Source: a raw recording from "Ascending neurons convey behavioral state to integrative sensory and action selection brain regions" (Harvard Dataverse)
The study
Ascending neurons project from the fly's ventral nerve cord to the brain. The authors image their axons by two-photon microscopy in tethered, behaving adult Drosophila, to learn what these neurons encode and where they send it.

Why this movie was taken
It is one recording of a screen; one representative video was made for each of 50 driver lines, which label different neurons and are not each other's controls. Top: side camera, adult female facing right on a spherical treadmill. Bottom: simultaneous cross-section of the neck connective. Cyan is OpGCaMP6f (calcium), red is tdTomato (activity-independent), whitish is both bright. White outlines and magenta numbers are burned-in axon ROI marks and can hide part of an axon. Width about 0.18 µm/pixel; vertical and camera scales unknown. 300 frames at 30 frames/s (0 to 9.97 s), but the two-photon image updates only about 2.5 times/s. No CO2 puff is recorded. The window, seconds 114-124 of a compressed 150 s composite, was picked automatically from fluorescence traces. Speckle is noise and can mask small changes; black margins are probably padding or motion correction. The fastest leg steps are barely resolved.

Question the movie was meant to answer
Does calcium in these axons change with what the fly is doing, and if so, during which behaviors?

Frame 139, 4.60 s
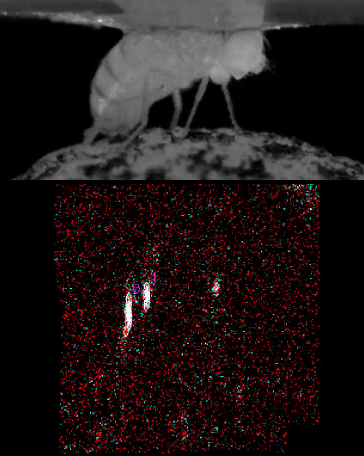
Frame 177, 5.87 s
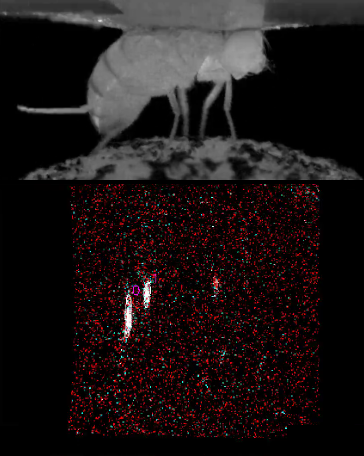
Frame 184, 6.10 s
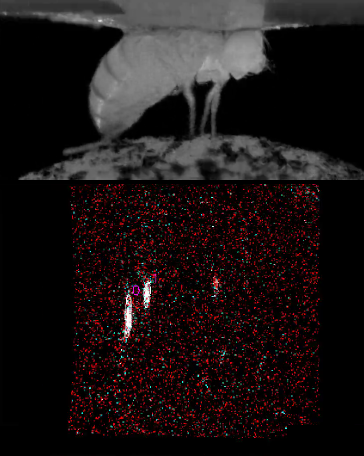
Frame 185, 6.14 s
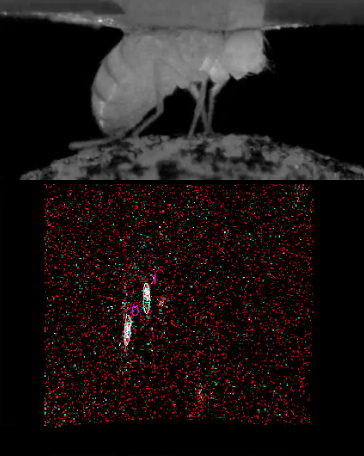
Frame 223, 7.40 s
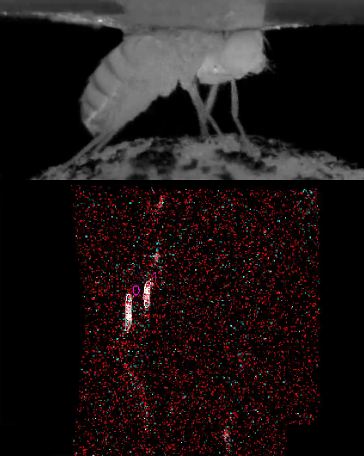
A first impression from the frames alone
Calcium in the axons seems to rise before or just as the abdomen bends, in both strong episodes. Seen: in the scan on screen at 3.70 s the shorter axon is already filled with GCaMP overlap, although the abdomen is only starting to lower and reaches the ball near 4.0 s. At 9.37 s GCaMP overlap has already broadened in both axons while the abdomen tip is still raised; clear bending starts near 9.57 s and the strongest scan follows at about 9.77 s. Established: GCaMP lags spiking, so firing should come even earlier. Inference: if the order holds, feedback from abdominal contact or stretch cannot start the signal. A preparatory motor signal, leg effort or a state change that also recruits abdominal flexion would fit better. Two episodes and scans 0.4 s apart make this a lead, not a result.

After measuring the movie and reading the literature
Moonwalker axons brighten with abdomen bending; order unresolved
In one fly, two axons that carry signals to the brain brightened in both of the episodes when the abdomen curled down, but each image took about 0.4 s and we do not know whether its time stamp marks its start or its end, so the movie cannot show whether the nerve signal or the bend came first.

The order of events cannot be decided from this movie. The test that the claim needs, recorded acquisition times, is not in the excerpt, and my substitute did not settle it.

What is seen: in one fly, both labelled moonwalker ascending neuron (MAN) axons brightened in both strong abdominal bends (2 of 2). Green/red rose from 0.31-0.42 at rest to about 0.95-1.0, at z 8.6-11 per axon at 4.10 and 9.77 s. Bending and ratio correlate at r = 0.86 over 25 scans (circular-shift p = 0.037). Three other lines with bends of similar size gave 0.05-0.37, but they label different neurons and are not controls.

What is not established is a lead. The abdomen passes 1 px at 3.63 s and 5 px at 3.70 s, the frame on which the first bright scan appears; the second bend starts at 9.50 s. A scan lasts about 0.4 s. If the stamp marks its start, the axons were scanned at about 3.86 and 9.53 s, and calcium leads in 0 of 2 episodes. If it marks the end, they were scanned at about 3.46 and 9.13 s, and it leads in 2 of 2. The second episode has no clean onset either, since the ratio was already raised from 8.53 s.

Which convention applies? The Methods align data to pulse onset, and the scan stamped 2.87 s shows a large tissue shift just as vigorous movement begins. Both favour a start stamp. But over 24 scans displacement fits motion after the stamp no better than before (r 0.46 vs 0.23, P = 0.16), the difference almost vanishes without that one scan (0.42 vs 0.38), and another metric leaned slightly the other way.

My reading, about 65%, is coincident recruitment: strong leg effort with abdominal flexion, and a lead created by slow scanning. This is inference. Pushing was not scored, and total camera motion explains little while the fly moves (r 0.09), so general movement is a poor account. A true lead stays at about 15% and abdominal feedback at about 13%. Feedback alone fits badly with the modest rise at 2.87 s, when the abdomen was lifting, but it is not excluded as the first reader argued.

Processing matters. Scan rate, clipping (up to 42% of core pixels at ceiling), and an excerpt chosen from the fluorescence traces could each shape the apparent timing; the choice of window also favours large signals.

The nearest known paper, Chen et al. 2018 (PMC6197219), reports MAN activity when flies push down on the ball and says it cannot establish whether the signal precedes the behavior. The source paper reports MAN encoding of pushing and backward walking. Only an association with abdominal bending, in one fly and two bends, is left as new.

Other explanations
1. Signal that truly leads the bend (preparatory, efference or state change), about 15%. For: end-stamped scans would put calcium ahead in 2 of 2 episodes by 0.2-0.4 s, and at 8.29 s in a quiet gap before movement; correlation highest one scan later. Against: start-stamped scans give 0 of 2; the Methods wording and scan 87 favour start, weakly.

2. Feedback from abdominal stretch or contact, about 13%. For: in start-stamped time the bend precedes the bright axon line in 2 of 2 (by 0.16-0.23 s and 0.03 s). Against: ratio rose at 2.87 s while the abdomen was lifting, and at 8.53 s with only 2-3 px; it stayed high at 6.93 and 7.33 s with bend near 0, which slow decay may explain. Not excluded, contrary to the first reader.

3. General locomotion rather than effort, about 5%. For: rises at 2.87 and 8.53 s with movement. Against: r 0.09 with total motion while moving, ratio near rest at 3.27 and 8.13 s during or just after brisk stepping.

4. Motion, focus or clipping artefact, about 2%. Tissue shifts strongly and both channels clip, but the ratio changes two to three fold at z 5-11 in both axons.

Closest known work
PMC6197219 (opened in passages), Chen et al. 2018, nearest: dMAN events (748 left, 746 right, 5 flies) go with bimodal anterior-posterior ball rotation when flies extend all six legs and push down; left and right correlate at r = 0.96. They state they cannot establish whether the signals precede the behavior. Same: MAN line, preparation, bilateral rise, unresolved order. Left as new: only the association with abdominal bending, in one fly, 2 strong bends.

PMC10076225 (opened): source; MANs encode pushing and backward walking.

PMC10274802 (opened by keyword): cites ascending histaminergic neurons firing before wing motor output, by electrophysiology; different neurons.

PMC7710706 (opened by keyword): MDN circuits for backward walking; abdomen points tracked, no MAN abdomen result found.

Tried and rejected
Displacement timing as proof of a start stamp: not significant, step metric slightly contrary, shear unrelated to motion. Phase correlation of a ball patch failed; patch matching aliases in fast steps, so pushing and walking direction were not scored. Whole-window green sums were contaminated by ROI outlines; eroded cores were used. A small change at frame 81 is about a quarter of a normal update, probably a compression refresh; excluded. An earlier draft called the lead an artefact; withdrawn, because the stamp convention is not established.

